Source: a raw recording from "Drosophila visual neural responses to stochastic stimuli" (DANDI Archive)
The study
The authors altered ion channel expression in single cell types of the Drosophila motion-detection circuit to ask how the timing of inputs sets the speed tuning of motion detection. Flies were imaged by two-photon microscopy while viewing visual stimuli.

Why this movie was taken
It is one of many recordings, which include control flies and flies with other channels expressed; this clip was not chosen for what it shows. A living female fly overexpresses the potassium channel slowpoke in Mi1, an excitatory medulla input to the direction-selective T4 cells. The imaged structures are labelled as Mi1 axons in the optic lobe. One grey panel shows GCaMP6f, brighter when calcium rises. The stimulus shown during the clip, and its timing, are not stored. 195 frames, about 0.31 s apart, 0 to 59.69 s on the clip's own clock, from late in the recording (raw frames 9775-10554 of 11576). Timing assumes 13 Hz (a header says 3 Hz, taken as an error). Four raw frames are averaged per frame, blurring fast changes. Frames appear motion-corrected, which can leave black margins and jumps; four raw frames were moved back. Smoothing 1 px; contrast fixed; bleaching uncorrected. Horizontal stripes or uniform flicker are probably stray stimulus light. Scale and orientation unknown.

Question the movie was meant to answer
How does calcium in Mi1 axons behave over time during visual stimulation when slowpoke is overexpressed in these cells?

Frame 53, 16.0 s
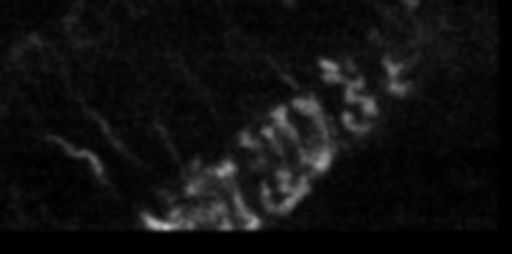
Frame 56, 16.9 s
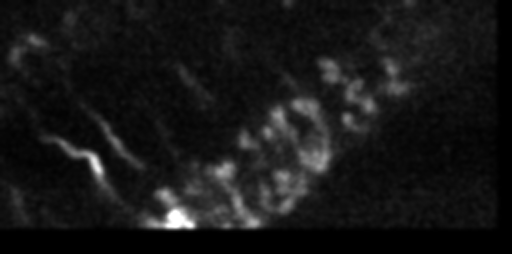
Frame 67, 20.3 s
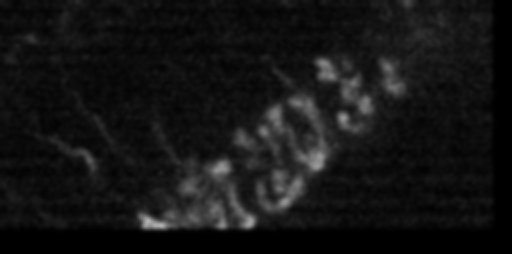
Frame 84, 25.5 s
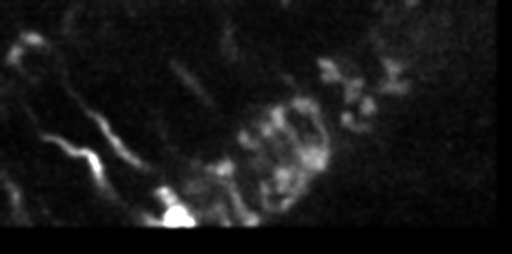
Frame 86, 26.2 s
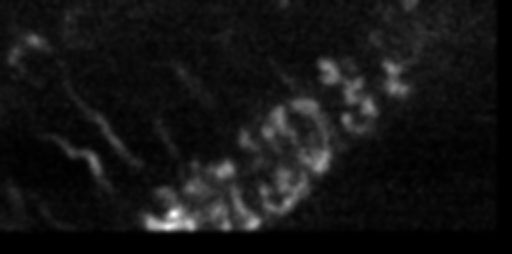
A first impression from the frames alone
Pulse rhythm differs between raised periods, from separate bursts to a near plateau. Seen: pulses about 1.0 s apart at 17.2-19.1 s, about 1.4 s apart at 27.4-30.2 s with returns almost to the low level, and a mostly sustained high signal at 45-48 s with small ripples before a dip at 48.6 s. Established: GCaMP6f and the four-frame averaging smooth fast modulation. Inference: each period may present a different temporal frequency, so slow patterns give resolved pulses and fast ones fuse into a plateau. The modulation depth in each period would then be a direct measure of how fast this slowpoke-expressing neuron can follow, which is the quantity the study needs. Irregular intrinsic bursting is an alternative, and aliasing from about 0.31 s sampling could also create false slow pulses.

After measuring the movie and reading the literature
Mi1 pulses partly follow random flicker, not rhythms
Irregular calcium pulses in a row of fly visual neurons are partly predicted by stray light from an apparently random flickering screen, but the edge neuron's change from separate pulses to a near plateau is partly a display limit and otherwise unexplained, and nothing shows that each period had its own flicker speed.

Mi1 neurons carry brightness-increase signals to the T4 motion detectors. In this slowpoke-expressing fly, calcium rises for about 5 s in every 10 s and breaks into pulses. The first reader proposed that each period shows a different flicker frequency, slow ones giving separate pulses and fast ones a plateau.

First, what failed. At the edge terminal and its shafts, where the finding was made, I cannot show what drives the pulses: the strict stray-light test gives p 0.07-0.17, and stray light explains only 12-17% of their variance. The stimulus record and raw-rate frames needed to settle it are not available here.

The pulses are real and their times match the report. A set rhythm is not shown. Intervals vary inside a period, and 0 of 15 spectra have a significant peak, although two periods give similar best frequencies in three regions and each has under 20 samples. The plateau is partly a display limit: 12-57% of the terminal pixels are clipped then. In pixels that never clip, the depth contrast shrinks from 0.50 versus 0.13 to 0.22 versus 0.15, and row4 shows the opposite order. Unclipped shafts are still shallower during the plateau, so clipping is not everything.

Stray light in neuron-free areas becomes more variable in six of seven raised periods; the first, 0-5 s, is raised without it. In row2 and row3 the previous frame's light relates positively to calcium in 5 of 5 periods (p 0.025 and 0.017). Row4 does not pass (4 of 5, p 0.14), and 45-50 s is the weakest period in the pooled row (0.05-0.14). In four other flies (two slowpoke, one control, one NaChBac) the pooled relation is positive in 23 of 23 windows (p 0.001-0.008). A delayed relation cannot be added light, but two of these flies have a less clean background.

I infer that the screen shows random luminance flicker and that row pulses partly reflect Mi1's ordinary ON response. The dataset title, "visual neural responses to stochastic stimuli", agrees. Mi1 voltage is already known to correlate positively with white-noise luminance (PMC8891015). The source paper could not be opened.

Could processing have made it? Four-frame averaging and 0.31 s sampling can turn fast modulation into false slow pulses or a plateau; fixed contrast clips the terminal; a 60 s excerpt gives few periods. No projection is stated. Focus change is not excluded. Local luminance or a slow gain change could explain the rest of the edge plateau. Pulse depth per period should not be used as a measure of how fast this neuron follows.

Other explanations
1. A different fixed temporal frequency per period: about 7%. For: intervals by eye; three regions agree near 0.56-0.61 Hz at 25-30 s and 0.76-0.81 Hz at 55-60 s, though common drive of any kind gives that. Against: 0 of 15 significant spectra, uneven intervals, disagreement at 15-20 s, record title. Aliased fast periodic flicker not strictly excluded.
2. Intrinsic bursting or slow state/gain changes as main cause, especially in the edge neuron: about 15%. For: leak explains only 17% of terminal and 12-13% of shaft variance; leak-regressed residuals remain shared (terminal-shaft1 0.67, terminal-row2 0.54, row2-row3 0.84); terminal and shafts fail the strict test. Against: an imperfect, pooled luminance proxy would also leave shared residuals; pulses follow leak in the control and NaChBac flies too.
3. Stray light simply added to pixels: about 2% for the pulses. Leak SD 31 raw units against 122-830 for signals. It does inflate zero-lag correlations (0.2-0.6 even in low periods).
4. Focus or movement as main cause: about 6%. Shift is weak; the sharpness index is uninterpretable alone.
5. Clipping: a definite contributor to the terminal plateau, not the whole, since unclipped shafts are also shallower then.

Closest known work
Nearest opened: PMC8891015 (passages): patch recordings of Mi1 and other T4 inputs under 60 Hz binary white noise; Mi1 voltage correlates positively with luminance. Same: Mi1 follows random light with ON sign. Differs: voltage, known stimulus, no channel manipulation; here GCaMP6f and stimulus inferred from stray light. Left as new: nothing established; only the unexplained edge-neuron plateau in one fly.
PMC8371135 (passages): ternary white-noise receptive fields in OFF-pathway Tm9; different cell.
PMC9041195 (abstract only): stimulus light crosstalk in two-photon imaging, treated as a nuisance.
PMC3628981 (abstract only): slowpoke and rhythmic larval locomotion; different neurons.
Could not be opened: PMC9474608, PMC4243710, PMC7003801.

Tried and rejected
Circular-shift null for leak prediction: kept only as a first pass, because it ignores shared onset timing; the epoch-shuffle null is stricter and removed significance in terminal, shafts and row4. Spectra against AR(1): nothing significant, low power. Frozen noise: no consistent match; best r about 0.56 in 70 tries. Zero-lag correlation as evidence: dropped, contaminated by added light. Leak row-decorrelation in other2 and other4 is incomplete (0.24, 0.15 at 100 rows), and other2's background follows calcium early on, so out-of-focus signal contaminates the proxy there. The map in a check was not leak-subtracted. Slowpoke-control kernel comparison not attempted: frames too coarse, too few flies.

